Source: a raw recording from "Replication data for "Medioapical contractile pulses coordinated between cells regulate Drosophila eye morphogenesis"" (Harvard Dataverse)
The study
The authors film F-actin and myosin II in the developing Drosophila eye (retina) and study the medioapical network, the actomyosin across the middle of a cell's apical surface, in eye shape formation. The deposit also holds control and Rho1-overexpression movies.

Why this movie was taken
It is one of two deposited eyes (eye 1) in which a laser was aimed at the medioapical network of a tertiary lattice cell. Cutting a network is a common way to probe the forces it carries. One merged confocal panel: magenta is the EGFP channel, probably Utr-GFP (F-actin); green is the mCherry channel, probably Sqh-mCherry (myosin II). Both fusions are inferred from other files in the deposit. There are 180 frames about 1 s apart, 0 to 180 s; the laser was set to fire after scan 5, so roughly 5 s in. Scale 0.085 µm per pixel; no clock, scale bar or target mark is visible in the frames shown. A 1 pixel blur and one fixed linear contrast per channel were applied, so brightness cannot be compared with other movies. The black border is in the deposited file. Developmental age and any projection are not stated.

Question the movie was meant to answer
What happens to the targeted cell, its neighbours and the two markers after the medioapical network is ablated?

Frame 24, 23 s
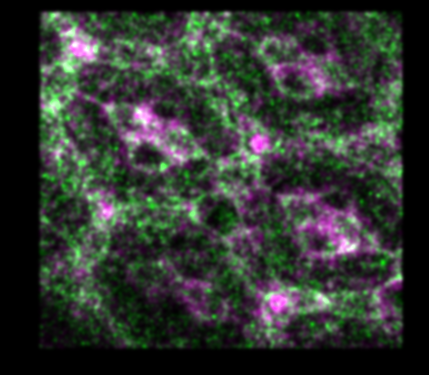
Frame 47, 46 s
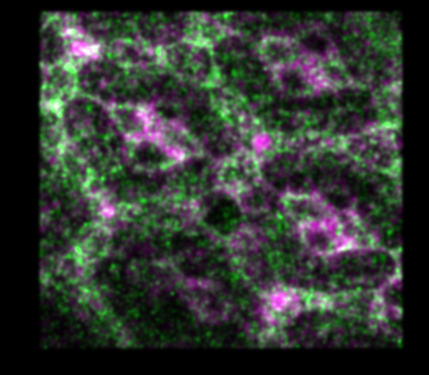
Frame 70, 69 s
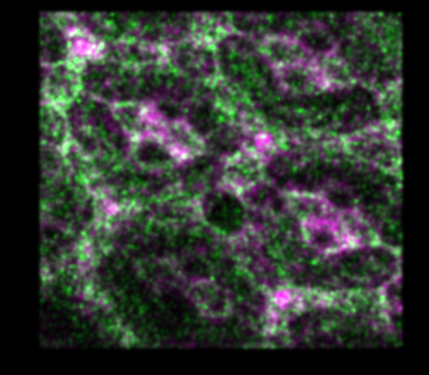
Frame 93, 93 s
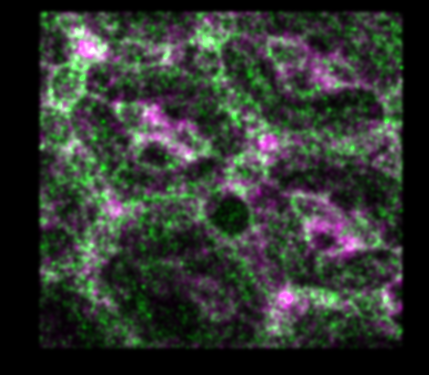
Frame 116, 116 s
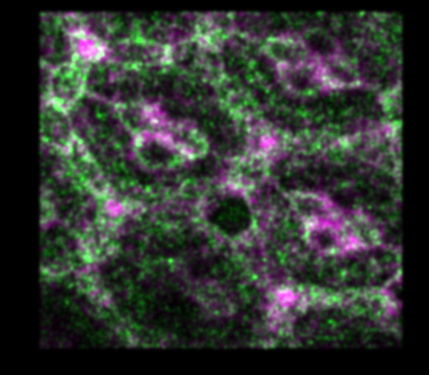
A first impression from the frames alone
The F-actin reporter nearly vanishes while a diffuse myosin pool remains, which network disassembly alone does not explain. Seen: within the first minute the targeted apex becomes almost empty of the F-actin signal, darker than the neighbouring primary cells, but keeps weak, diffuse myosin to the end. The earlier notes put apical F-actin near a sixth of its starting level by 46 s, with more than a third of the myosin left at 23 s. Established: an actin-binding reporter (the identity Utr-GFP is itself inferred) should become diffuse when filaments disassemble; it should not disappear from the cell. Inference: the EGFP pool was bleached, leaked out, or moved below the imaged depth, while a less bleached or slower pool of mCherry-tagged myosin stayed. The movie may therefore report loss of fluorescent protein as much as loss of the network. This bears on whether the absence of rebuilding is real.

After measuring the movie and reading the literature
Laser cut removes actin signal more than myosin
In two of two laser-cut fly-eye cells, the actin reporter at the cell's top falls to almost nothing and barely returns in three minutes, while a weak, even haze of myosin label stays at about the level of other actin-poor spots; whether the labels were bleached, lost or moved out of view was not tested.

What made the signal disappear is untested: there is no bleach-only shot, depth stack, free GFP or phalloidin. What follows is counted in two cut cells, one per eye.

A laser was aimed at the actomyosin mesh across the top of a tertiary lattice cell. The first reader saw the actin reporter nearly vanish while faint myosin remained, and suspected lost fluorescent protein as well as lost mesh.

The observation holds in 2 of 2 cells. GFP in the core falls to 7.4% and 2.4% of its start, mCherry to 22% and 14%. The black level, read from the noise, is near zero, so display offset does not create the difference. An uncut GFP movie shows no comparable hole.

The two labels differ against their surroundings. None of 85 readings from in-plane actin-poor spots has GFP as low as the hole, yet 61 of 85 have as much mCherry or more. The myosin haze is thus ordinary; the missing GFP is not. The haze is flat with little texture, and light from other depths may supply much of it, nearly all in eye 2 early.

Timing suggests two steps. Much label goes in the first frame after the shot, which fits direct damage or bleaching. GFP then falls further with time constants of 14 and 5 s, and in eye 1 the hole grows from about 5 to 9 um2, which fits network failure, widening, dilution or escape. GFP regains only a few percent of its start.

Some measurements go against a simple bleaching account. In the centre GFP already loses more than mCherry in the first frame in both cells; only a wider disc in eye 1 gives equal losses. mCherry drops at once in a ring around the hole more than GFP does, beyond 83 untargeted rings and 30 later times. But that deficit is patchy and does not refill, so it may be real myosin loss or moved edges and not a bleached halo.

My best account is mixed: direct label damage plus network loss, with reporters of unequal diffuse pools, at about even odds. Leakage of the actin reporter, or displacement by a swelling, remains open. The first reader is partly supported: disassembly alone does not readily give GFP this low, but the residual myosin needs no special pool.

Whether a cut is a cut or a bleach is a known concern. The nearest paper opened uses lack of GFP recovery over 30 s as its test (PMC11518831). The source paper could not be read. This is a modest caution about controls: absence of rebuilding in these two cells should be read with care.

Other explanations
1. Pure bleaching of an intact network. For: loss within one frame; mCherry deficit nearby. Against: GFP falls on for 5-14 s, the hole grows about 1.8 times in eye 1, and GFP regains only 0.074 to 0.13 and 0.024 to 0.059. About 0.07.

2. Rupture and leakage of the reporter. For: GFP below all 85 in-plane readings, slow second phase, almost no return. Against: mCherry stays ordinary, so leakage would have to favour GFP; a bound or large myosin could do that. Untested; about 0.17.

3. A swelling, or the apex moving out of plane, displaces label. For: smooth rounded hole that grows. Against: mCherry stays ordinary. No z data; about 0.14.

4. Offset, scatter or out-of-focus light fakes the residual mCherry. Offset is excluded by the noise test. Some untargeted in-plane spots have mCherry as low as 9.8-15.7 while the hole has 14-31, so light from elsewhere could supply half or more of it, and in eye 2 at 40-60 s nearly all. About 0.12 as the whole cause.

5. First reader's 'less bleached or slower pool of mCherry'. In the core, mCherry does retain more, including at once. In the ring it is the label that falls more. Neither settles bleaching against pool size.

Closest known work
Nearest: PMC11518831 (passage opened), C. elegans spermatheca, GFP-labelled actin fibres cut by laser. Same: severed-or-bleached question; no GFP recovery over 30 s is taken as evidence of cutting. Different: fibres, one label. Left as new here: a two-label comparison in two cut fly-eye cells.

PMC7263567 (passages opened): follicle cells, UV laser; a legend says GFP is lost in the middle of the cut bond. Membrane marker; no residual signal compared in those passages.

PMC6424563 (passages opened): Xenopus medial-apical cut with apical expansion; bleached Actin-mNeon recovers to 77% in controls. No actin-myosin residue comparison in those passages.

PMC9117934 (passages opened): pupal wounding protocol; bleaching only from long imaging. PMC7132776 (opened): no match for 'ablat' or 'bleach'.

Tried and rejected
- Equal first-frame loss in both labels: withdrawn as a general claim. It holds in eye 1 at radius 8-10 px; it fails in the centre and in eye 2.
- Even bleaching halo: not found; patchy and not recovering.
- Display offset: rejected by the noise test.
- A special retained myosin pool: not supported.
- Persistent myosin texture in the hole: weak (0.27 falling to 0.08 in eye 1; 0.17, 0.00, 0.05 in eye 2). The same test finds texture in untargeted discs (median 0.43-0.53), but some untargeted discs also read as low as -0.03 to 0.20.
- Imaging bleaching or focus drift: the far field falls about 5% across the cut; too little.
- Hole area in eye 2 and early mCherry area in eye 1: segmentation failed, not used.
- Projection and processing: the deposit does not state any projection for this file. A projection or flattening could mix depths and alter absolute levels and the residual mCherry fraction; the 1 px blur smooths texture and edges. None would produce a sudden drop confined to the targeted site at frame 6 in 2 of 2 movies. Frames were averaged only as stated.

